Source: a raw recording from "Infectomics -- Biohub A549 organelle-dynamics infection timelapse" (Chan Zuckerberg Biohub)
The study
Live A549 human lung adenocarcinoma cells carrying fluorescent reporters were imaged in 3D over time on Mantis, a combined label-free and light-sheet microscope, to follow organelles with and without virus. With this marker pair, the record lists nine fields of dengue-infected cells (MOI 5, well B4) and nine of uninfected controls (well C3).

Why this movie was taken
It is one uninfected control field, with no virus or vehicle added, for comparison with the dengue fields. Top panel: fluorescence, green = H2B (nucleus), magenta = CAAX (plasma membrane). Bottom panel: label-free phase of the same field, one plane. No channel reports infection. Scale 0.201 µm per pixel; 44 frames, 27.9 min apart, from 4.5 to 24.5 h after the other wells were infected (taking the archive's 'hours post perturbation' as the first frame). The fluorescence is a projection that may not span the cells' whole depth, shown at fixed contrast with gamma 0.7; bright parts can saturate. Bleaching, drift and focus are uncorrected, so brightness changes need not be biological. Fields of one well may overlap. The recording was not chosen for what it shows and may be uneventful.

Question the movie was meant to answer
How do the nuclei, membranes, shape, position and number of uninfected A549 cells behave over about 20 h, as a baseline for infected cells?

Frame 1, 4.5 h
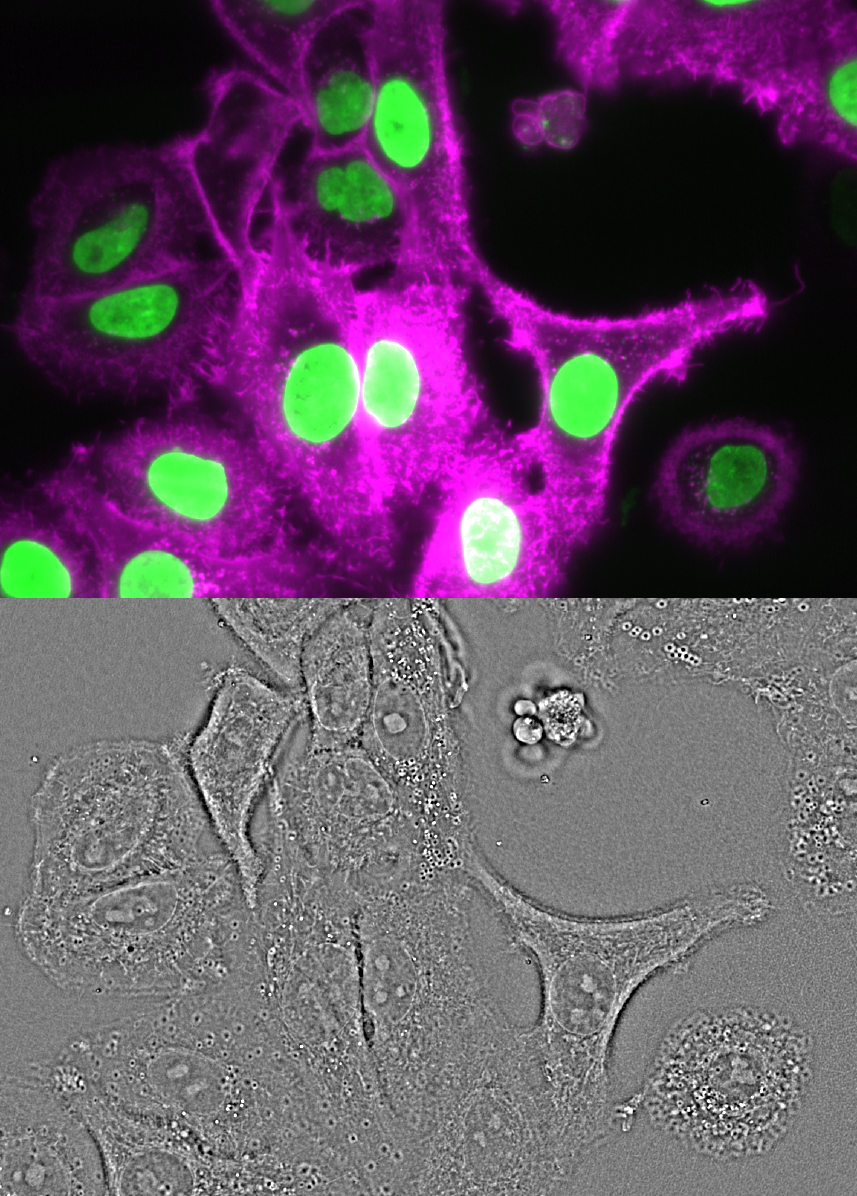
These uninfected A549 cells are living as a loose, well-spread epithelial patch in interphase, anchored to the substrate and to one another with open ground still available. A549 is a lung adenocarcinoma line that in culture grows, crawls and divides roughly once a day. H2B, built into nucleosomes, reports chromatin; CAAX, a lipid-anchored tag, marks the plasma membrane and some internal vesicles.

Most nuclei are smooth ovals with nucleoli visible in phase and no condensed chromosomes, so I see no clear mitosis. One nucleus is lobed, a common irregularity in cancer lines. Reporter levels differ widely between neighbours, probably reflecting unequal expression; one angular cell shows a nucleus in phase but almost no H2B, so H2B counts would miss it. Short CAAX-rich projections cover many cells, and one cell stretches a long arm into the gap, suggesting traction or migration that later frames can test. A solitary, discoid cell is packed with granules, while a cluster of refractile, blebbed bodies nearby is probably a dead cell or its remains, showing that some loss occurs without virus.

The movie asks how much movement, reshaping, division and death this population shows over 20 h, the baseline against which dengue effects must be judged.

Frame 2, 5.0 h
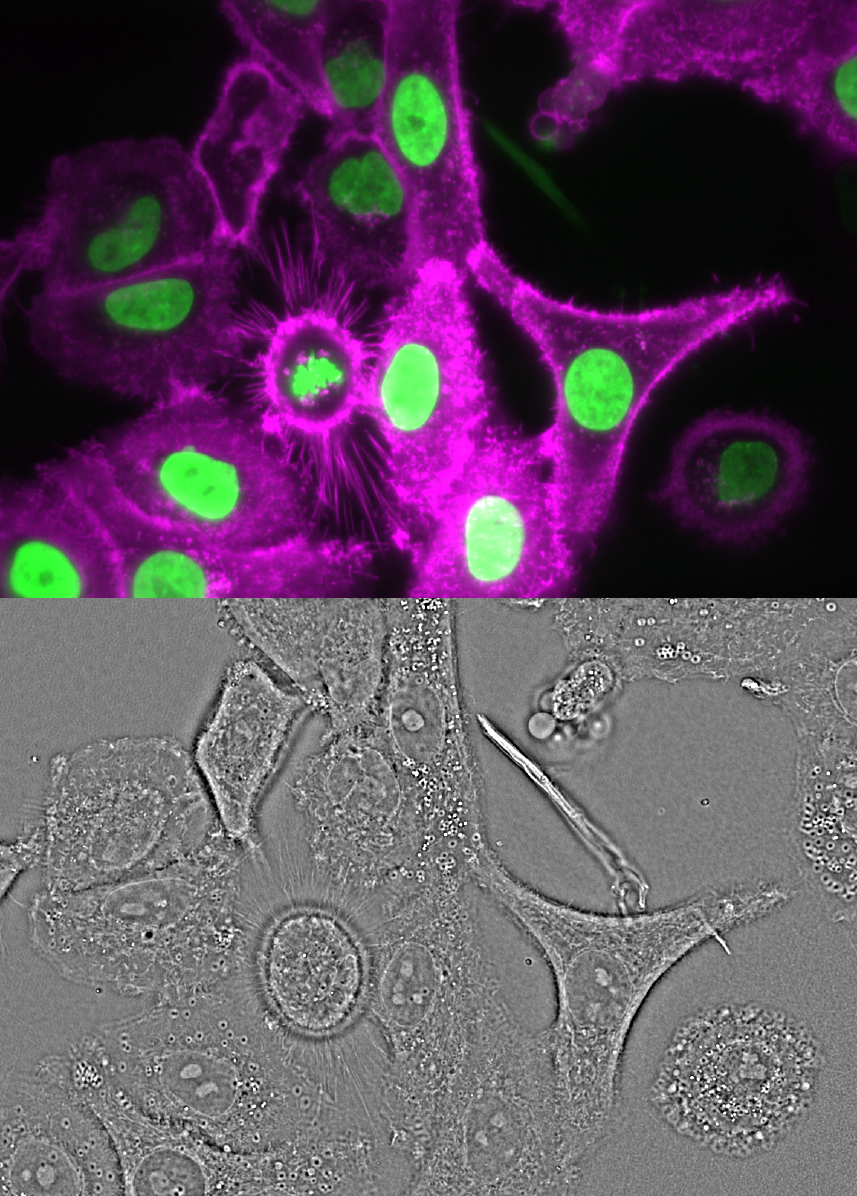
One cell has entered mitosis within 28 minutes. The large, well-spread cell at the centre of the patch has rounded to about 19 by 24 µm, and its H2B-labelled chromatin has gone from a broad oval to a ragged, condensed cluster, with no nucleoli or nuclear outline left in phase. This fits prometaphase or early metaphase, with the chromosomes not yet in a clean plate. In hindsight its large nucleus at 4.5 h was probably in late G2.

Rounding in other cells comes from Cdk1-driven loss of focal adhesions [PMC9106588] plus cortical tension and osmotic pressure, which make room for the spindle. Here CAAX-rich retraction fibres radiate up to about 20 µm, still tethering the cell to its former footprint, which in other work guides spindle orientation and later respreading [PMC7614879]. CAAX-positive vesicles lie beside the chromosomes.

The angular, H2B-poor cell has shortened its tail, while the other neighbours stay in interphase. H2B across the field falls by about a quarter in this one interval, most likely bleaching rather than a change in chromatin.

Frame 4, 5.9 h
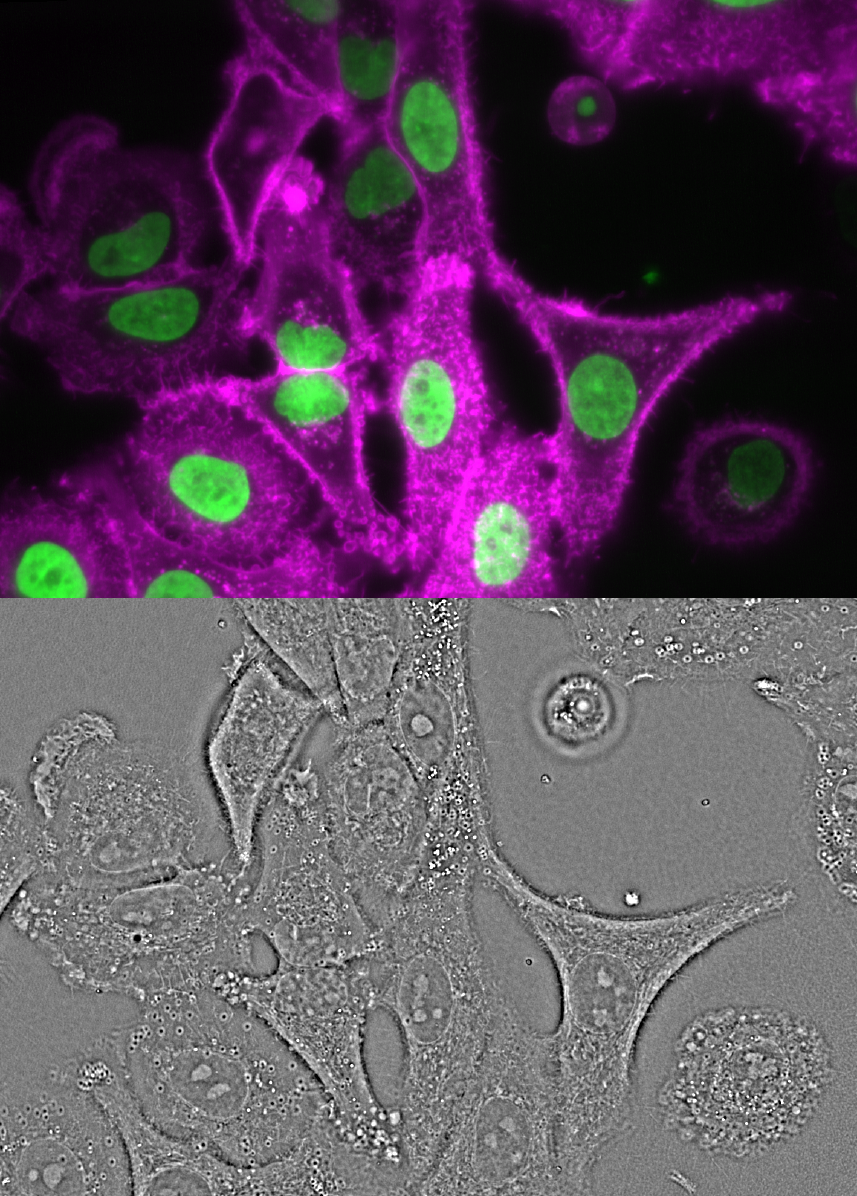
The central cell has completed chromosome segregation and furrowing, and its two daughters are returning to interphase. Within 28 minutes of the condensed stage it had become two compact H2B masses with a CAAX-rich membrane between them, so anaphase onset and ingression fell between frames. By 5.9 h both nuclei are larger and less dense, fitting Cdk1 inactivation, envelope reassembly and chromatin decondensation. A thin midbody bridge could still join the daughters, so final abscission is unproven.

The daughters respread quickly, pulling out in opposite directions to span about 65 µm, along the axis where retraction fibres were longest. This supports the idea that the fibres preserve the mother's footprint. Their outer ends are blebbed or ruffled, probably advancing edges, while both nuclei stay against the new boundary, with CAAX vesicles on the far side, perhaps recycling or Golgi membranes near the centrosomes.

The blebbed body is now a sphere holding one small H2B spot, strengthening the case for a dead cell with shrunken chromatin. A cell at the patch's edge extends a curled ruffle.

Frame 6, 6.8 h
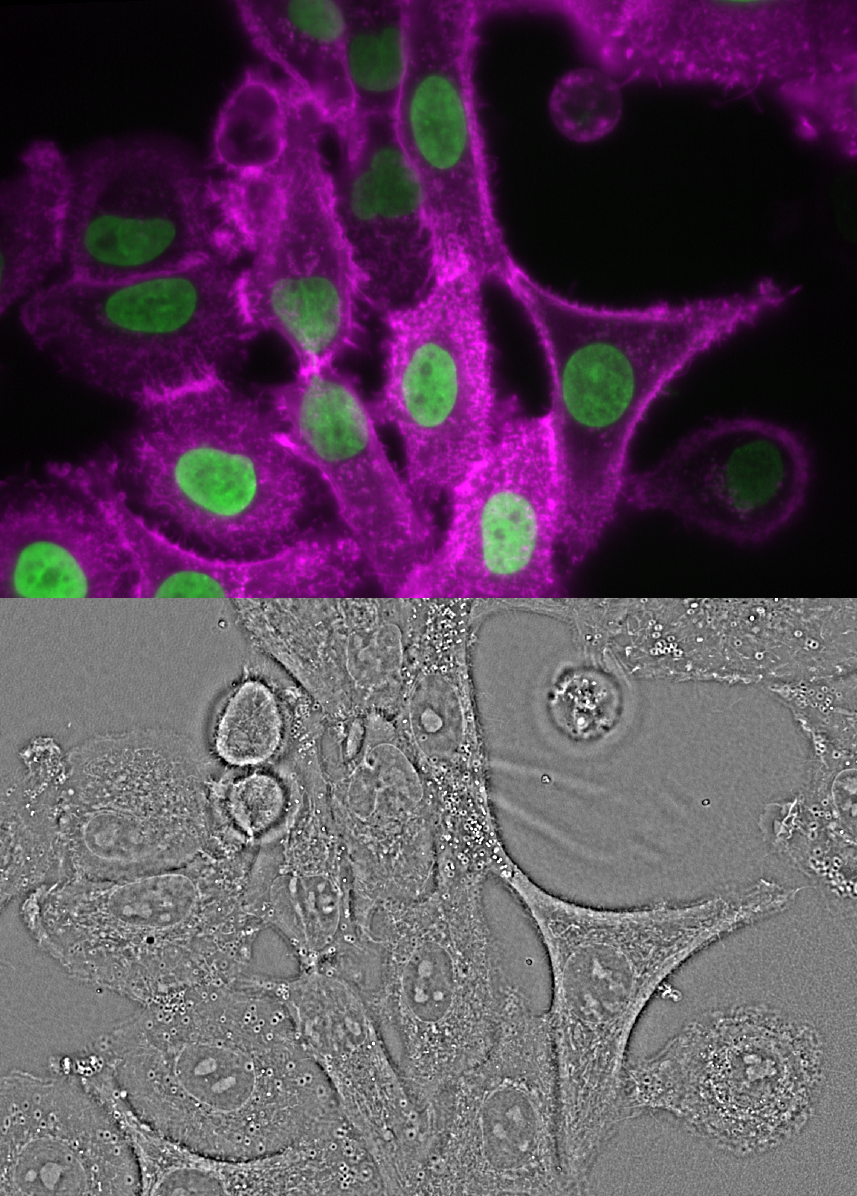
A second cell has most likely divided, this time almost unseen by H2B. The angular, H2B-poor cell rounded to about 18 µm with short retraction fibres by 6.4 h, and phase shows two smooth, abutting round bodies 28 minutes later. That sequence fits mitotic rounding and cytokinesis better than apoptotic fragmentation, but no chromosomes were visible. The lower body looks smaller, perhaps only because one plane cuts it differently; respreading would settle it. H2B counts would miss this division.

The first pair's daughters pull apart as they respread, drawing their broad shared boundary into a narrow, CAAX-rich connection, probably around the midbody. Their nuclei enlarge, dim and regain nucleoli in phase, fitting G1 re-entry. Both taper toward the connection, and their H2B tails meet across it as a thin neck. That is the first sign that chromatin is trapped in the bridge rather than the nuclei merely being pulled out of shape.

The solitary discoid cell has polarised, sending a protrusion that reaches its triangular neighbour, so it is alive and motile. The presumed dead cell has lost its H2B spot, consistent with chromatin breakdown or defocus.

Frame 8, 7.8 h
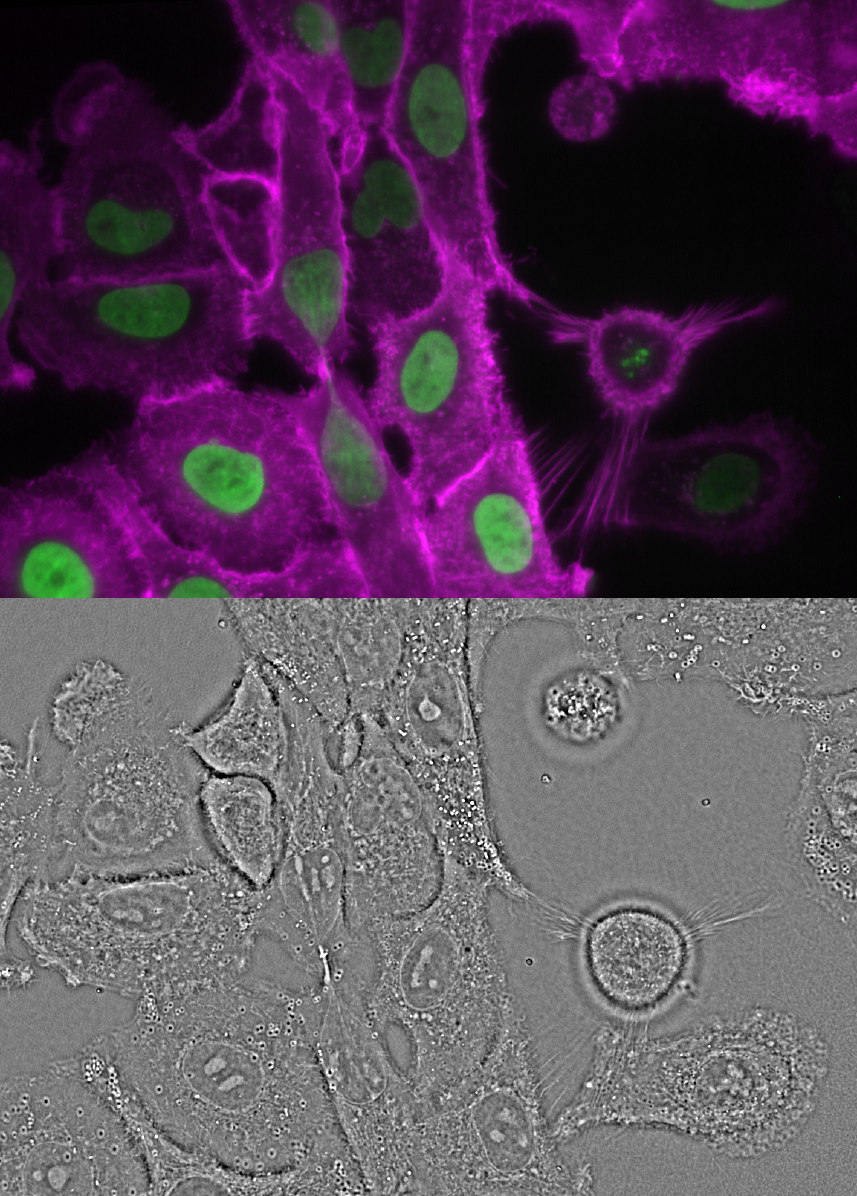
The triangular cell has most likely entered mitosis, going from fully spread with an intact nucleus at 7.3 h to a smooth sphere about 18 µm across at 7.8 h. CAAX-rich retraction fibres run to its three former corners, so its adhesion footprint persists. Its H2B has shrunk to a few small clumps, fitting condensed chromosomes lying largely outside the projected depth; apoptotic chromatin is less likely without blebbing, but only later division would settle it. The solitary cell has pushed a broad lamella onto the vacated ground.

The H2B-poor pair has respread into two angular cells of similar size sharing a boundary, confirming division and suggesting the earlier size difference was transient.

In the first pair, the daughters are joined by a probable chromatin bridge: both nuclei are drawn into points, and a continuous H2B thread runs from one to the other through the connection. It holds more H2B relative to CAAX than nearly all other membrane edges, so membrane signal leaking into the H2B channel is unlikely to explain it. In other cells, such bridges delay abscission for hours through Aurora B [PMC8699595], and traction stretches the nuclei.

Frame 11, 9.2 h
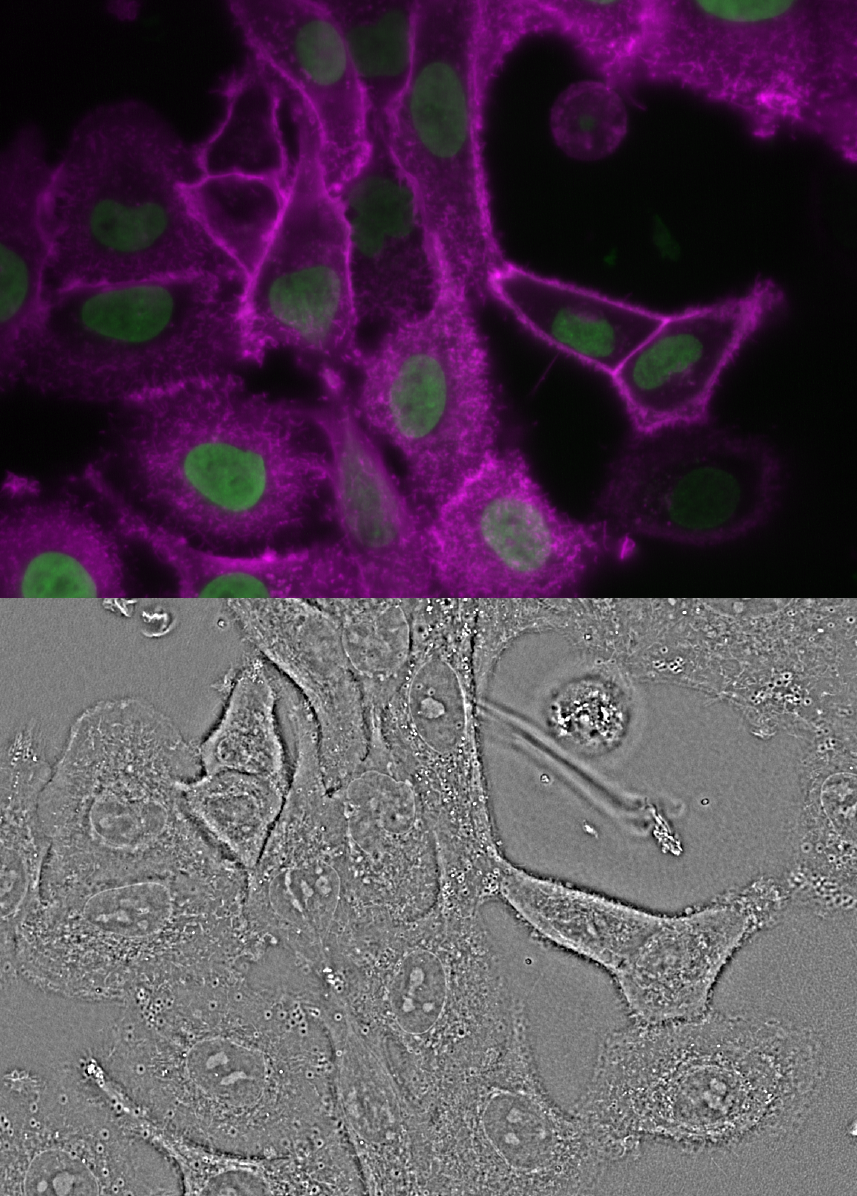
The triangular cell has divided, so its rounding was mitosis. Fully spread at 7.3 h, it had become two cells by 8.2 h, so rounding, segregation and furrowing took under an hour. The daughters' ragged H2B masses then smooth and broaden, fitting chromatin decondensation and nuclear reassembly. By 9.2 h both cells are angular and share a straight CAAX-rich boundary. They respread toward two of the mother's corners as most retraction fibres vanish, but have not regained the third, toward the patch's lower edge. The old footprint therefore guides respreading without fully dictating it.

The first pair stay joined. The H2B thread between their nuclei is continuous to 8.7 h and thinner but still traceable at 9.2 h, and its CAAX-rich knot dims without disappearing. The upper nucleus becomes blunter while the lower stays tapered, so tension on the two sides may differ. A chromatin bridge nearly four hours after furrowing is late for ordinary abscission and fits a delayed cut.

The presumed dead cell's H2B spot is visible again, so its earlier loss was probably defocus, not chromatin breakdown.

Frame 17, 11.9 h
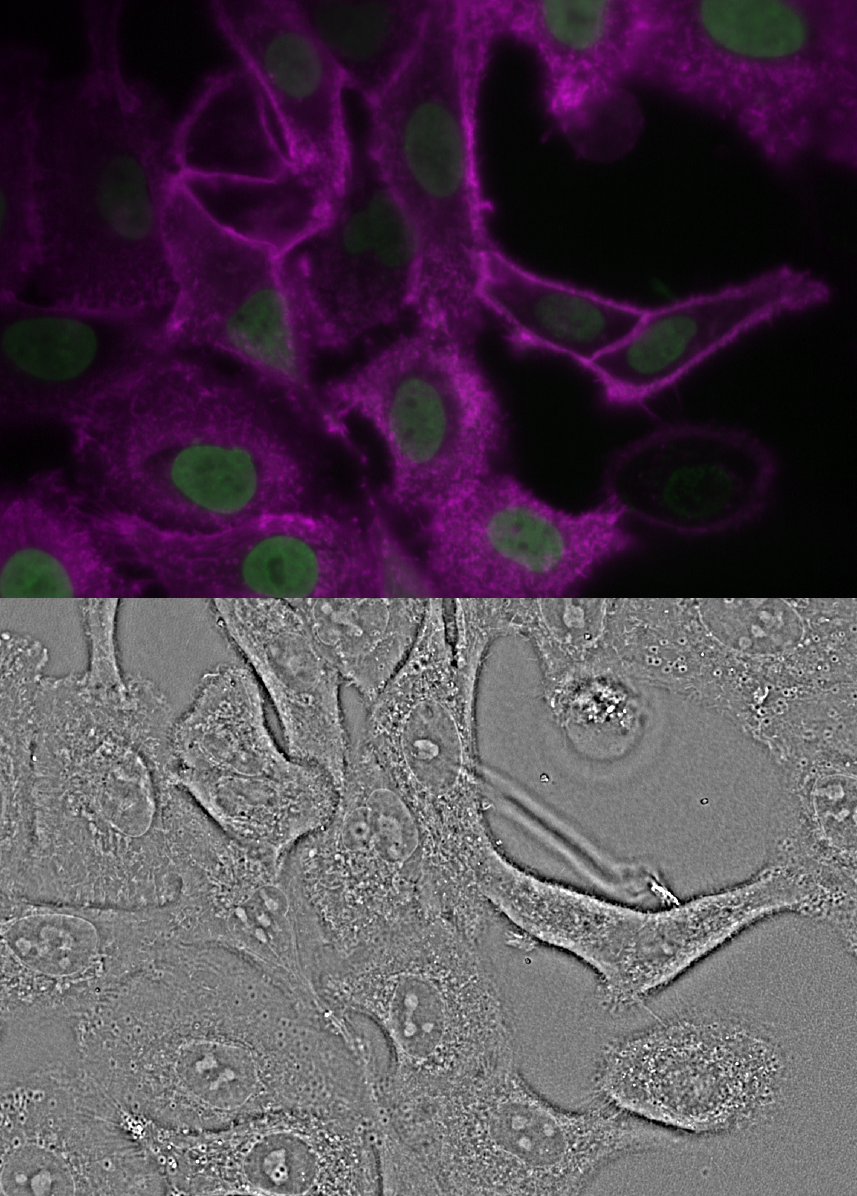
The solitary cell is entering mitosis, while the rest of the patch stays in interphase and trades ground by traction and retraction. Between 11.5 and 11.9 h the solitary cell pulls in its lamella, its nucleoli fade in phase and its H2B changes from a smooth oval to coarse threads and a rim against the nuclear edge. This is prophase: chromosomes are condensing before full rounding, so the retraction is part of mitotic entry rather than ordinary crawling.

The first pair's upper daughter lost its long upper process between 9.6 and 10.1 h, probably by adhesion release and actomyosin contraction, and the lower H2B-poor daughter spread over the vacated ground within the next hour or two.

The first pair's chromatin bridge persists. An H2B thread spans the connection at 9.6 h and still trails from the upper nucleus later, drawn into a point as the lower daughter crawls away. By 11.9 h the thread is faint and beaded, and phase shows a thin strand between the cells.

The triangular cell's outer daughter has stretched its arm to the cell across the gap. At 11.0 h a CAAX-rich ruffle from an advancing cell reaches the presumed corpse; engulfment is possible but unproven.

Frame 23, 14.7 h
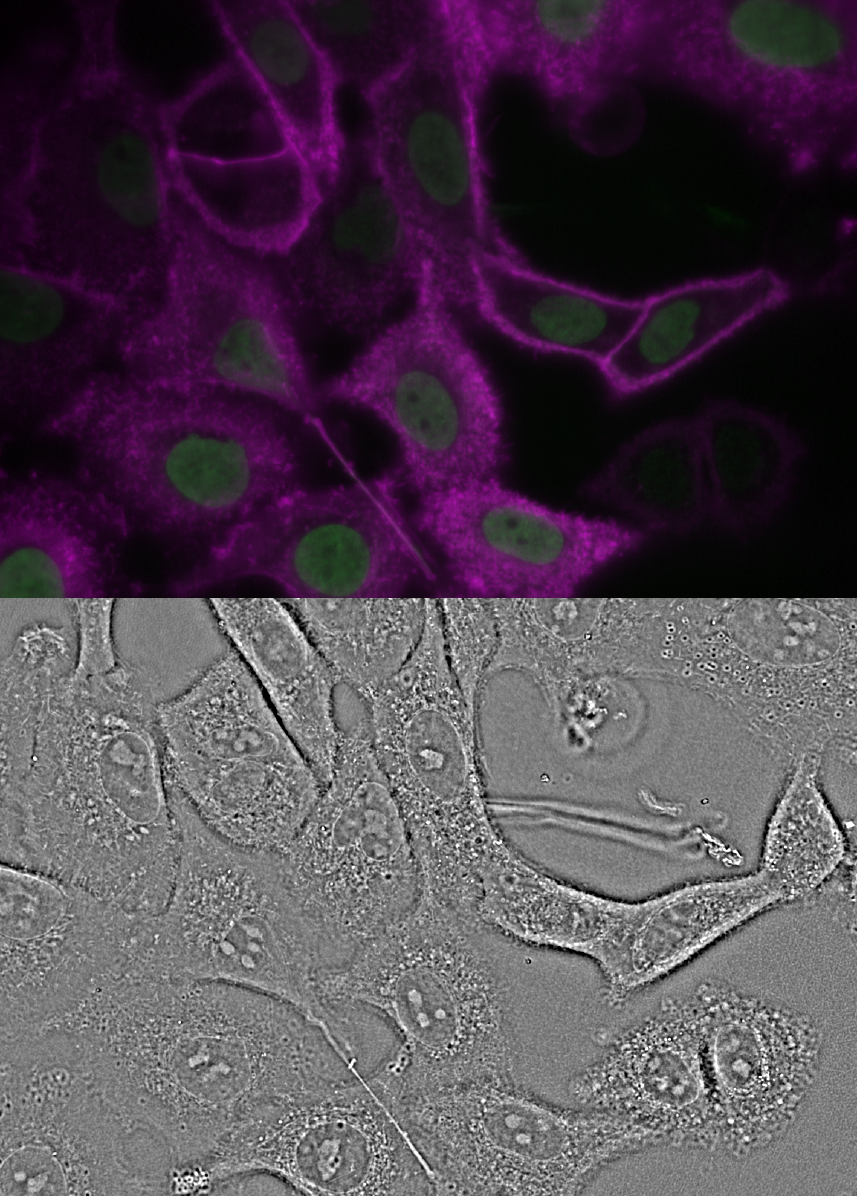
The solitary cell has divided, completing the mitosis begun by 11.9 h. By 12.4 h it is a sphere about 21 µm across with H2B aligned in a narrow band, fitting a metaphase plate; by 12.9 h there are two cells. Prophase to separated daughters thus takes about an hour. They flatten against a straight shared boundary and recover nucleoli, so they are back in interphase. Broad neighbour contact is evidently not needed for this.

The first pair remain joined about nine hours after furrowing. As the lower daughter crawls out of view, their connection is drawn into a taut, CAAX-rich strand about 40 µm long, with a phase-dense bead that could be a midbody. A thin H2B line now runs along the strand toward the pointed upper nucleus, with more H2B relative to CAAX than nearly all other membrane edges, so the bridge most likely still contains chromatin. Its far end, and so the lower nucleus, lies outside the field.

A cell across the gap rounds by 14.3 h and is angular by 14.7 h, probably another division, cut off by the field edge. The H2B-poor pair pulls in its lower corner and becomes more compact. The presumed corpse is still not engulfed.

